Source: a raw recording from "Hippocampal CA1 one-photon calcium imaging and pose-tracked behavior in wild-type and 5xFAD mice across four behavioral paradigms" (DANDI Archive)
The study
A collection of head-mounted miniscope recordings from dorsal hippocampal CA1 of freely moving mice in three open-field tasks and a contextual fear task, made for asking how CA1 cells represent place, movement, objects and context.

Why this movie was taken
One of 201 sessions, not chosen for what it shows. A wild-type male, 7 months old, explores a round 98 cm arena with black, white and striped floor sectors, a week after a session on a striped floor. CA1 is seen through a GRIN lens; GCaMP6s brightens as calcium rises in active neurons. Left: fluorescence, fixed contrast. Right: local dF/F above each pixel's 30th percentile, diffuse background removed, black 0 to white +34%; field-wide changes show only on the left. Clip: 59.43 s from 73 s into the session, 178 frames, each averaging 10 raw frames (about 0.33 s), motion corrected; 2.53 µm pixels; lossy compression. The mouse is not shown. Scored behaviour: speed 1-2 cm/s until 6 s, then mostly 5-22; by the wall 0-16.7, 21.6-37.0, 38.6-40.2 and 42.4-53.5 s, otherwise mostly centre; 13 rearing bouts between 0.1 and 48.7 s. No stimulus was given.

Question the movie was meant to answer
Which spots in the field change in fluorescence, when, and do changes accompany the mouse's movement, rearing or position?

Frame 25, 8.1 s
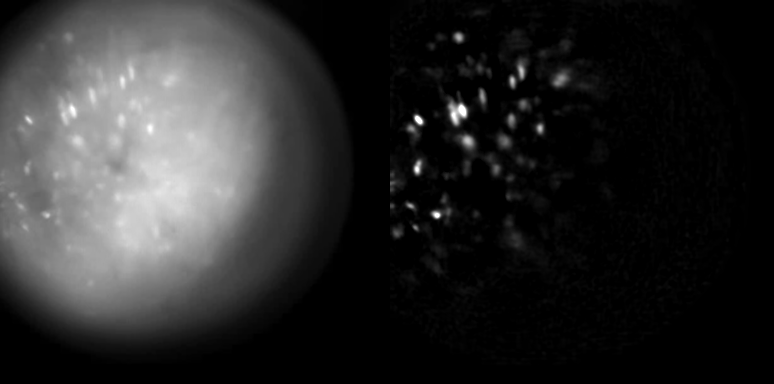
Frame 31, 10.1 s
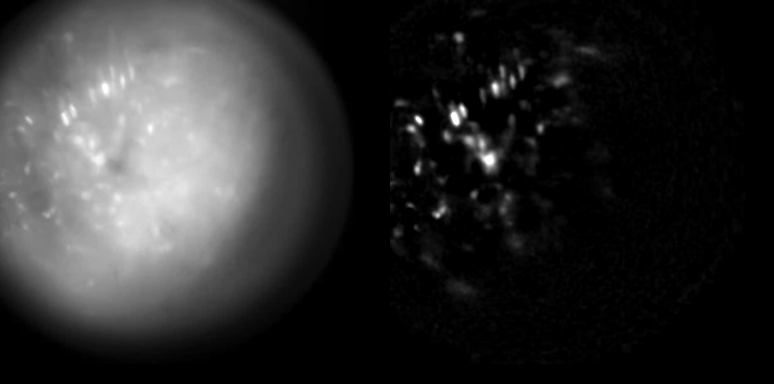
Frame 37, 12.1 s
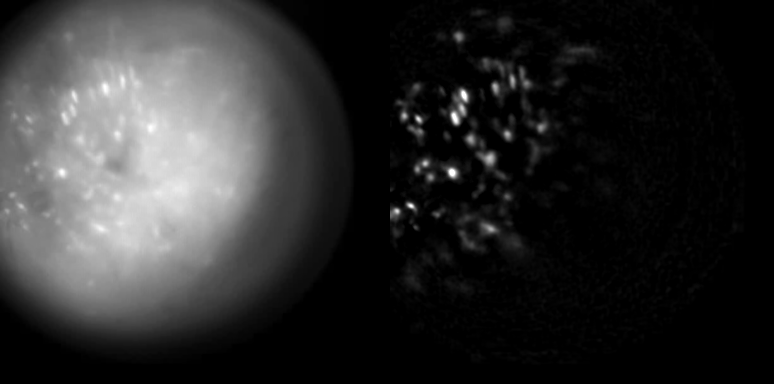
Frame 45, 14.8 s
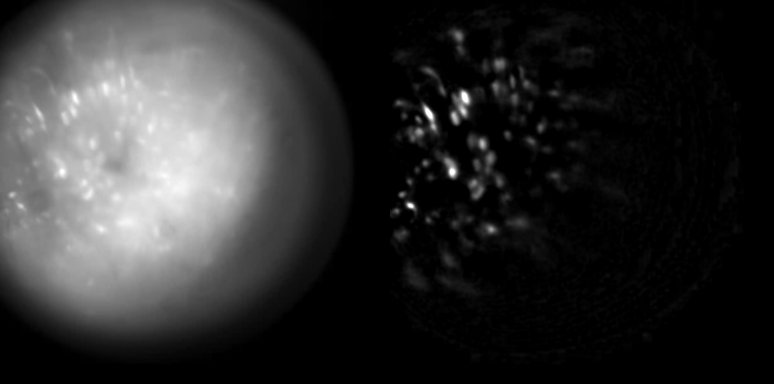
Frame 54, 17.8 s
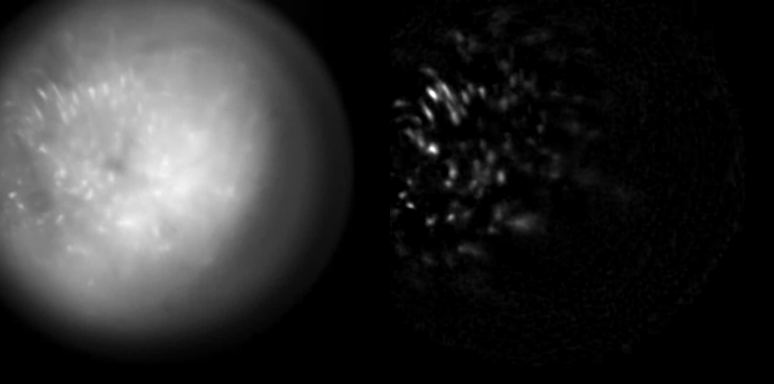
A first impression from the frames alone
Three cells active at 8-10 s appear to return together at 48-57 s, hinting at a recurring ensemble. Seen: the narrow second soma of the cluster (bright near 8.1 s), the group beside the dark patch and the upper-row soma (both bright by 9.4-10.1 s) lie at nearly the same sites, relative to the frame, as three later strong spots: the soma outward of the packed group (48.3-50.7 s), the inner-end soma of that group (from 50.4 s) and the upper-row soma at 56.4 s. The rough order is also similar, but stretched. The notes say population similarity is nearly gone after 10 s; a partial return near a 40-47 s lag would be hidden by such a short-lag measure. Inference: the mouse may have revisited a stretch of arena, which would be the first support for place tuning in this clip. Caution: somata are densely packed and I matched sites by eye, so chance overlap is a real risk.

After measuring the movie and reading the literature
Three cells fire twice; no ensemble shown
Three mouse hippocampal cells that lit up 7-9 s into a one-minute clip light up again about 41 s later, but among 231 imaged sources 10 return where about 8 are expected by chance, so the clip does not show a recurring ensemble and cannot test place coding.

Place was not tested: the mouse's x-y position is not supplied, and one minute holds a single pair of episodes. What can be tested is whether three cells active 7-9 s into the clip return with more companions than chance allows.

The three cells are real, and 3 of 3 re-fire. Onset-difference images from the unclipped panel place them within 1-2 px of their earlier sites at 48-51 s, where sources are typically 7 px apart; residual motion is at most 0.4 px. Their slow decays look like GCaMP6s. Averaging, display and motion cannot account for this, although one-photon overlap in depth remains possible. The reader's sequence needs correcting: the upper-row cell also fires at 49.7 s, so the lags are 41.3, 42.0 and 40.6 s, not stretched, and the late order differs. Of the tight group beside the dark patch, one member was matched; the 48.4 s spot is a neighbour.

The population does not clearly return. Of 231 sources, 43 start early and 42 late; ten do both, against 7.8 expected (p=0.23). Similarity between the two epochs sits within surrogates (p=0.48 traces, 0.29 rises), and of 18 strong early and 26 strong late sources one is shared. From 16 to 26 of 84 sliding windows show as much overlap as the target, depending on settings.

Some measurements lean the other way. After merging likely split sources at a lower threshold, 15 return against 10.6 (p=0.062). Six of the 15 largest early rises return, against 3.4 expected (p=0.09). The reader's 40-47 s lag range holds 28 cells against 21.6 (p about 0.025), and a narrower range that I chose from these cells holds 14 against 8 (p about 0.01-0.02). None is corrected for multiple testing. Without the three cells, merged counts fall to 20 against 16.9 (p=0.17) and 9 against 6.3 (p=0.15).

The null is bounded. Jittered implants of 30% of early cells were detected in 37 of 40 trials, 20% in 18 and 10% in 5. The lag measure finds strong recurrence in mouse H01 (z 6.1 against a surrogate limit of 3.2), so it can see a real case. A small group returning remains possible.

Both epochs were by the wall, slow and near the end of rearing, but these cells accompany only 3-4 of 13 rearing bouts; cause is untested. The record names no paper and searches found none. The nearest paper opened, PMC8775446, already shows CA1 cells firing on repeated visits with tracked position. Nothing new is left beyond three repeat firings in one animal, which chance can explain.

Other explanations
1. Small place-linked recurrence at the wall (about 10%). For: same cells, close lags, both epochs by the wall at 5-6 cm/s, nominal lag excesses above. Against: overlap and population tests not significant; excess not significant without the three cells. Untested: position.
2. Shared behaviour, slow movement around the end of rearing (about 7%). For: A's 6.7 and 48.0 s onsets are within 1 s of rearing ends at 7.3 and 48.7 s; B and C follow both. Against: A and B accompany 3 of 13 bouts (two of these count the same early episode), C 4 of 13. Cause untested.
3. Different neighbouring somata (about 3%). Against: 1-2 px agreement and matching shapes. Partly possible for C at 55.9 s; correct for the 48.4 s dark-patch spot. One-photon overlap in depth cannot be fully excluded.
4. Motion, display, averaging or excerpting artefact (about 2%). Against: shifts at most 0.4 px, separate onset times, signal present in the left panel. Averaging 10 raw frames limits timing to about 0.33 s and cannot create a repeat. Excerpting matters differently: one minute from a 10-min session gives only one pair of episodes.

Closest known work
Nearest: PMC8775446 (opened in passages). CA1 miniscope imaging of freely exploring mice; place cells judged by firing on repeated entries to a field, 25% of fields formed at first arrival. Same: CA1 cells re-firing in unrewarded exploration. Differs: many visits on a circular track with position, against one pair of episodes without position.
PMC9744181 (opened in passages): open-field CA1 cells sensitive to centre location and mobility, tested against shuffled data. Differs: single-cell tuning, no recurrence.
PMC9309498 (opened in passages): review listing shuffled or surrogate validation for ensembles; a criterion, not a result.
PMC12933062 (not opened; abstract): CA1 place cells lack topographic organisation; a lead only.
Left as new: nothing beyond the example of three cells in this clip.

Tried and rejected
- Fixed-lag excess: nominally positive in the reader's 40-47 s range and in my 40.5-42.5 s range, but not significant without the three cells or at the higher threshold. Kept as weak evidence against my reading.
- Stretched sequence: rejected.
- Rearing trigger: weak, 3-4 of 13 bouts.
- A different off-diagonal ridge (19.1/54.7 s, block 0.080, p about 0.005) and a centre-centre excess of 0.064: not pursued. Epoch-to-epoch r for the ridge is 0.02, the centre result rests on few visits with speed as a confounder, same-versus-different zone shows nothing here (p=0.54), and it varies between animals.
- First extraction script returned nothing and was replaced. Sources are simple rank-1 components. Splitting was suspected to inflate overlap, but merging 231 to 208 strengthened it slightly (p=0.12 to 0.062).
- Corrected in this version: my first report said 10 of the 15 largest early rises fail to return; the count is 9 of 15. It also omitted the 40-47 s lag result and gave power for unjittered implants only (30% detected in 12 of 12, 20% in 8 of 12, 10% in 2 of 12).

